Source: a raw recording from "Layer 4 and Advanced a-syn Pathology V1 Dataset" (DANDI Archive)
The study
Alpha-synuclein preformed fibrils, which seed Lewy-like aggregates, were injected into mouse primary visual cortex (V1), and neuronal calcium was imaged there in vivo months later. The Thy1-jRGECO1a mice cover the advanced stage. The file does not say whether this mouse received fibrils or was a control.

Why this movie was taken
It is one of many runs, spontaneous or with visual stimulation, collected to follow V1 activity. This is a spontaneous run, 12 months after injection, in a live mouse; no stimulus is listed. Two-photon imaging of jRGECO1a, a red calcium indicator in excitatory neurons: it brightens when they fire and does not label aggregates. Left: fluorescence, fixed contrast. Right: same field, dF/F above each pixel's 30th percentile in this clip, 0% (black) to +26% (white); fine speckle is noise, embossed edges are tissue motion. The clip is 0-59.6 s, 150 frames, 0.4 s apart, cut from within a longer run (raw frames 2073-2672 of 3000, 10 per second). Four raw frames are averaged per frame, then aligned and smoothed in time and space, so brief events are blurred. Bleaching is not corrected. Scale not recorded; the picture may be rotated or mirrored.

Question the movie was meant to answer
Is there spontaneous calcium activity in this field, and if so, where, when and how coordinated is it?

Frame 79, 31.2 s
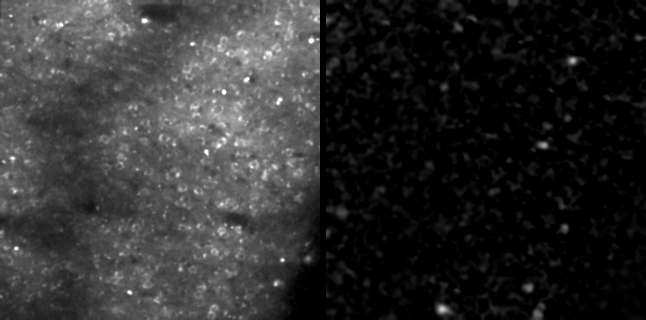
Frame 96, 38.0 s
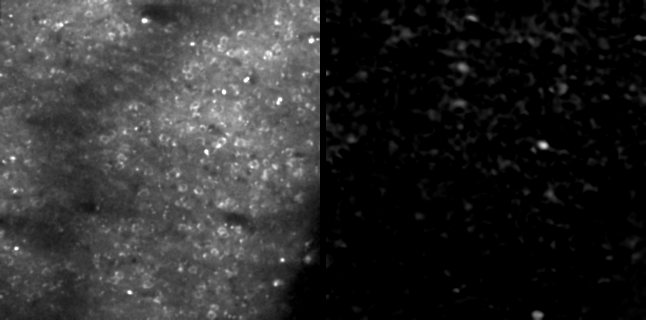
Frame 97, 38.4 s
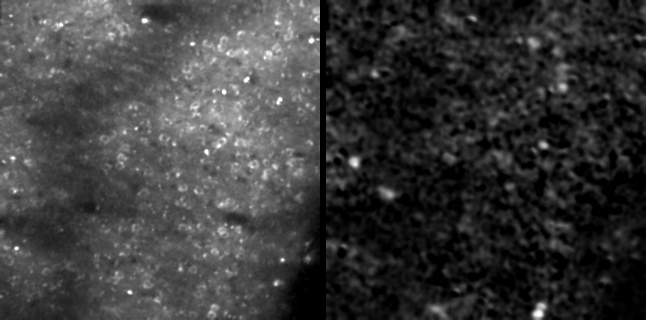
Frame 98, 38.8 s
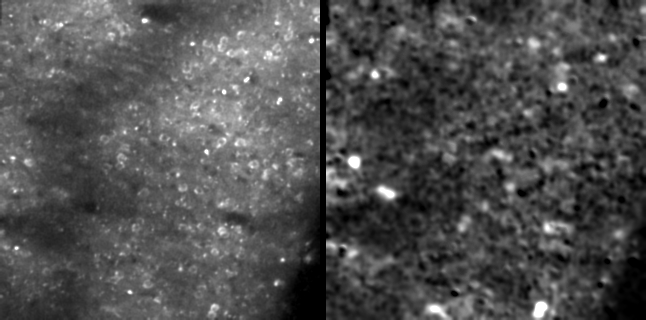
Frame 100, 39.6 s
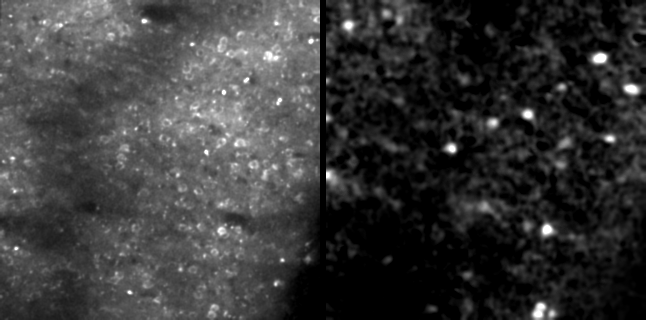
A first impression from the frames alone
One neuron fires mainly when the surrounding diffuse signal is low. Frames: this soma stands out at 27.2, 31.2, 32.0, 37.2-38.0, 49.2 and 50.8 s, mostly near-black backgrounds. It fades as the first bout grows and is not evident at the second bout's start. Earlier notes found the neighbouring solid spots steady while it brightened by about a quarter. Exceptions exist (30.0-30.4 and 51.6 s), and a dark background makes cells easier to see. Inference: it may be negatively coupled to the population, for example through inhibition during bouts.

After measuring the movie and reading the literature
A brain cell that ignores its neighbours' bursts
For one minute, one visual-cortex neuron flickered largely on its own schedule instead of following the tissue-wide glow that most active cells follow, but there is no solid sign that the glow switches it off.

The full-run test that the first reader asked for could not be run: only one minute of this field was available, with about ten events and three bouts. Within it, negative coupling to the population is not shown.

One soma right of centre does brighten repeatedly. Undoing the display gamma shows rises in raw fluorescence: 10% at 27.6 s, 16% at 31.6 s, 19% at 38.0 s and 22-29% at 50.8-51.2 s, with the ring around it within 2% and the adjacent solid spot steady. Each event spans several frames, and motion regression leaves them in place. Frame averaging and smoothing blur timing but could not create a rise confined to one soma (inference). Excerpting matters more: the coupling sign changes when single episodes are removed.

Firing 'mainly' in troughs is weak. Sixteen of 32 bright frames fall in the lowest neuropil third (p=0.03, chosen after viewing), the ten peaks span the 4th to the 93rd percentile (p=0.06), and 7 of 79 active cells score as high on the corrected index.

The raw correlation with neuropil is +0.02. It becomes -0.14 (p=0.11) or -0.21 (p=0.03, uncorrected) only as surround is subtracted, and is +0.31 raw before the reader's window. Several measurements lean the other way. Leaked surround light should make the raw slope positive, 0.20-0.47 for assumed leaks, yet it is 0.065, though within about one shift SD. In two of three bouts this cell fell more than any other active cell; it had just peaked, so decay and suppression cannot be told apart. My sensitivity was moderate: planted suppression was caught in 77% of trials at unit gain.

What stands out is weak coupling: one of 85 active cells is lower, the median is 0.50, and the cell is lowest among the 20 most variable. Four other movies contain none as low in 559 cell entries, but their shared signal is larger, so the comparison is not like for like. Coupling rank is also unstable between halves of this clip (rho=0.15), so the label 'soloist' holds for this minute only.

I therefore read it, at about 75%, as a weakly coupled neuron. The nearest paper I opened describes soloists as one end of a continuum in V1 (also 22, 29); nothing beyond a further example is new. Cause, cell type and behaviour are untested, and injection status is not recorded, so no link to pathology can be made. I found no source paper.

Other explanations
1. True negative coupling or suppression in bouts: about 17%. For: (a) and (b) above; corrected r is slightly negative in both halves (-0.09, -0.09) and -0.19 without two bouts; trough index. Against: absent in the raw trace; +0.31 raw in frames 1-68; corrected p=0.11; a minimum this low or lower across cells occurs in 98.5% of shifts. At 1.0x subtraction 6 of 86 cells reach p<0.05, target included, about 4 expected. Sensitivity is limited: planted suppression was found in 42%, 77% and 100% of trials at gains 0.5, 1 and 2. Inhibition itself is untested.
2. Subtraction or display alone: about 3%. Against: absolute rises. The negative correlation does depend on the subtraction factor.
3. Motion or focus: about 2%. For: r=0.43 and -0.46 with y and x shift (<=0.35 px); motion plus trend explains 26% of variance. Against: residuals stay +5, +11, +13, +23% in frames 70, 80, 96, 129.
4. Firing just before bouts: about 3%; best positive-lag raw correlation 0.13; no event-based test was run.

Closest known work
Nearest: PMC13171287 (opened, passages): macaque V1/V4; population coupling is a continuous spectrum from choristers to soloists, citing Okun et al. 2015. Same: a weakly coupled V1 cell. Differs: spikes, macaque, attention task. Left as new: only one example, in a jRGECO1a mouse of unknown injection status; no new principle.
PMC7224697 (opened, passages): mouse visual cortex calcium data, broad distribution of population coupling. Differs: population analysis, no fibrils.
PMC6557841 (opened, passages): mouse V1; its introduction says pyramidal cells can be choristers or soloists. Differs: focus on interneuron subtypes.
PMC8643497 (opened, passages): PFF-seeded mice, S1; greater activity and whisking-related correlation. Differs: region, direction.
PMC5823956 (opened, passages): neuropil subtraction can give negative signals.
PMC5030095: not opened, abstract only.
PMC4449271 (Okun 2015): tried, not in the open collection.

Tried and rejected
Tests the claim needs: full run (not available); raw r with surround (no negative coupling); comparison with all active cells (an outlier in weak coupling, not in significant negative coupling); same cell in another run (field differs, not testable). Also tried: surround factors 0-1.2 (sign depends on factor); split and leave-episode-out windows (sign unstable); motion and trend regression (events survive); variance-matched cells and leak-slope estimate; planted suppression; lag correlations (no clear lead). Coupling rank is only weakly stable: split-half rho=0.15, p=0.17, for main, so one minute may not fix a cell's coupling; across two runs of the other 1127 field rho=0.25 for 94 cells.

